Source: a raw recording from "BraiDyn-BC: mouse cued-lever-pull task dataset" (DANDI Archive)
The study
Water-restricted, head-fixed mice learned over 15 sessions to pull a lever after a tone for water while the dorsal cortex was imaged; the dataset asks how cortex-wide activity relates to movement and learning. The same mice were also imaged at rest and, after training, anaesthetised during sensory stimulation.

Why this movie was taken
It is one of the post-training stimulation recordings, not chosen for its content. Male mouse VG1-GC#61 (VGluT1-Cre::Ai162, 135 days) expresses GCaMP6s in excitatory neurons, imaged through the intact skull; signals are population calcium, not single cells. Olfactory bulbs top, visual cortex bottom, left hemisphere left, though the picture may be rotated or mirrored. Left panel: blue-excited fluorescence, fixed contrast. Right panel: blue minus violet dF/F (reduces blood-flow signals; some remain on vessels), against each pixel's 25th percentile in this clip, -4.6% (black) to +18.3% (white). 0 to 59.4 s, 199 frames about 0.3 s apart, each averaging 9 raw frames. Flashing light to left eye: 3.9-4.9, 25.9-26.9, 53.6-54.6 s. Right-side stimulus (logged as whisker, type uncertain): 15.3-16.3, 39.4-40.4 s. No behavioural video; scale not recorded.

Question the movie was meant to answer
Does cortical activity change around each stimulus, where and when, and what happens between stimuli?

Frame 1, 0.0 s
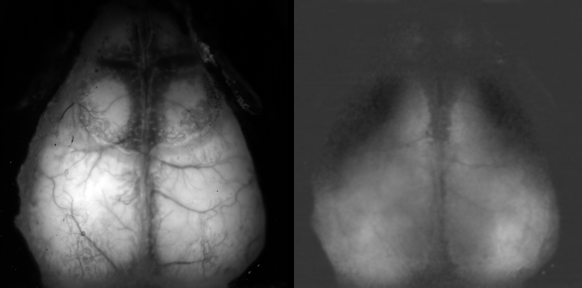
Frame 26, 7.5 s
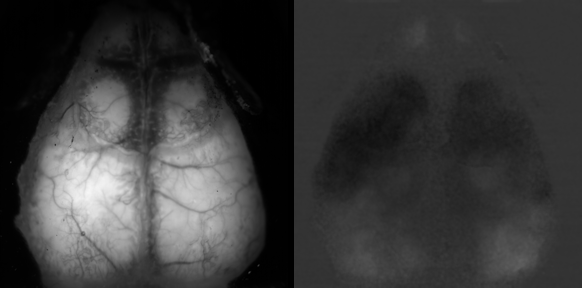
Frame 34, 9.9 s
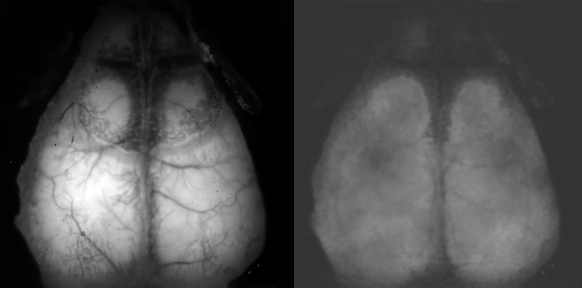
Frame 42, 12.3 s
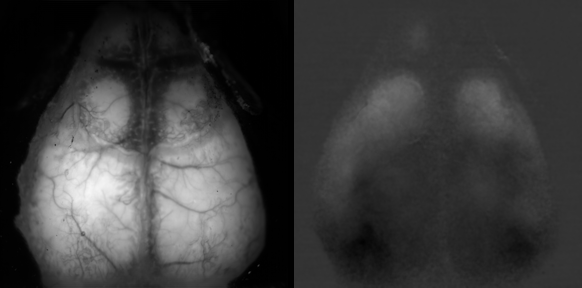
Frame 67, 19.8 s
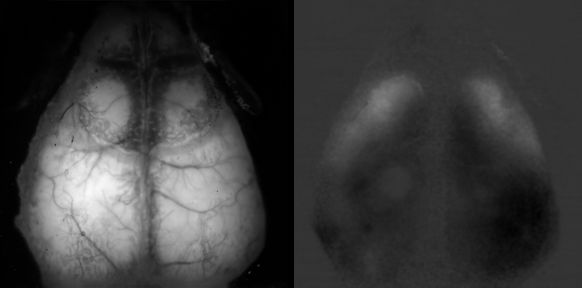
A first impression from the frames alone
Two neighbouring frontal territories behave as opposed networks, and medial frontal cortex joins the posterior one. Seen: medial frontal cortex is active with posterior and midline cortex while anterolateral frontal cortex is at or below baseline (0.0, 23.7-24.0, 27.0, 28.8, 52.5, 55.2 s). By 59.4 s paired medial strips run from frontal to posterior midline between deep lateral troughs. The reverse occurs at 20.1, 47.4 and 57.6 s, when the anterolateral strips are active and medial frontal cortex is in a trough. A sign difference between adjacent tissue cannot come from a shared illumination change. Known: rodent midline frontal and retrosplenial areas are strongly interconnected. Inference: the slow waves run on two competing networks (midline-posterior and anterolateral-orofacial), so 'frontal-posterior alternation' is too simple a description.

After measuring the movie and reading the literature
Outer frontal cortex drifts apart; not opposed networks
In one minute of brain imaging from an anaesthetised mouse, the inner frontal cortex followed the back midline of the brain more closely than the outer frontal cortex next to it, but the two frontal regions still tended to rise and fall together, so they are not opposed networks.

First, what counts against the finding. Medial and anterolateral frontal cortex are not opposed: they stand on opposite sides of their means in 26 of 199 frames, fewer than the 42 expected from unrelated timing (p=0.006), and this holds in 6 of 6 movies. When medial frontal cortex is in a trough, anterolateral cortex is also below its mean in 22 of 25 cases. Removing the global signal, a test the first reader asked for, puts medial frontal cortex with the anterolateral side here (0.61 against -0.22), and it stays nearer the posterior midline in only 2 of 6 movies. Atlas registration, the full recording and awake rest could not be tested, and violet was only estimated.

What stands: most of the chosen frames are as described. At 24.0 s medial frontal, posterior midline and anterolateral values are 10.3, 10.4 and 0.3%; at 20.1 s they are -2.4, -1.7 and 3.7%. In uncorrected correlations, medial frontal cortex follows the posterior midline (0.82) better than its anterolateral neighbour (0.41), in 198 of 216 box placements here and in 6 of 6 movies from three mice. It fails at the front edge of the frontal lobe.

Anterolateral and posterior midline activity is nearly uncorrelated here (-0.03). It is negative only below 0.15 Hz (-0.52, p=0.05), in 1 of 6 movies. At wave frequencies both relations are positive, so competing slow-wave networks are not supported. The other anaesthetised mouse is almost synchronous.

The best description (about 75%) is a dominant shared fluctuation plus a partly independent anterolateral component, with medial frontal cortex a graded mixture: the two neighbours predict it at R2 0.82 in held-out halves, though less well in some awake halves (0.35, 0.44). This is description; cause, mechanism and the name 'orofacial' are untested.

Could processing produce it? Light scatter and smoothing could blur a real border into a gradient. The 0.3 s averaging hides fast delays. Baseline subtraction sets which frames look 'below zero', but not the correlations. The 60 s excerpt matters: medial-anterolateral coupling is 0.12 in its first half and 0.54 in its second. Motion is negligible and blue alone agrees.

The source passages read do not discuss this. The nearest opened paper, PMC10991327, already reports central-peripheral alternation in anaesthetised mouse calcium imaging; PMC7869084 reports a similar layout in fMRI. What is left as new is one clip in which anterolateral frontal cortex is unusually uncoupled: modest interest.

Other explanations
1. Two competing networks, medial frontal in the posterior one (first reader). For: raw affiliation 6 of 6 movies; slow-band AL-RSP -0.52, though negative in only 1 of 6 movies; AL-RSP negative after global-signal removal in 5 of 6, which that step itself favours. Against: opposed frames below chance in 6 of 6; after global-signal removal here MF sides with AL (0.61) against RSP (-0.22). About 12%.
2. Travelling wave with a delay. For: AL-RSP correlation -0.41 when RSP leads by about 0.9 s. Against: phase inconsistent across frequency. 0.3 s averaging hides most cortical propagation, so not excluded. About 8%.
3. Haemodynamic, illumination or motion artefact. Against: blue alone agrees, motion negligible, violet estimate small. For: the violet estimate shares some of the correlation layout. About 3%.
4. Sensory drive. Against: 28 of 31 opposed frames listed in a check lie outside stimulus plus 1 s; post-stimulus changes vary in sign. About 2%.

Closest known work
Nearest: PMC10991327 (opened, passages): mouse wide-field calcium imaging; co-activation patterns under anaesthesia mainly alternate between central and peripheral cortex, with waves between retrosplenial and lateral cortex varying by anaesthetic. Same: medial/posterior against lateral layout and signal type. Differs: in the passages read, no medial-against-anterolateral frontal comparison.
PMC7869084 (opened, passages): lightly anaesthetised mouse fMRI; cingulate, retrosplenial and sensory activation with lateral cortical network deactivation, tied to the global signal. Differs: BOLD, slower.
PMC11116703 (opened, passages): group ICA under isoflurane; posterior-medial components dominate deep anaesthesia; cites retrosplenial connections with medial frontal cortex.
PMC5401891 (opened, passages): voltage-imaged slow-wave motifs, one from visual and secondary motor to primary motor cortex; window excludes far frontal cortex.
PMC9722264, PMC5328594 (opened, passages): background on sedation states and activity motifs.
PMC3928052, PMC6608481: not openable, leads only.
Left as new: only the graded frontal split and near-zero anterolateral-posterior coupling in one clip under this drug mixture.

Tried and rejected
Global-signal removal as support: it moves MF to the anterolateral side here, and MF stays nearer RSP in only 2 of 6 movies. Infraslow MF-AL opposition: -0.11, within null. Fixed-lag wave: inconsistent phase. Single-placement luck: 216 placements. Sharp border: graded profile. Artefact: blue-only and estimated violet. The opposed-frame test is two-sided in design and finds strong coupling where visible (MF-RSP 0 opposed against 49.8 expected); it was not shown on a known anticorrelated pair.

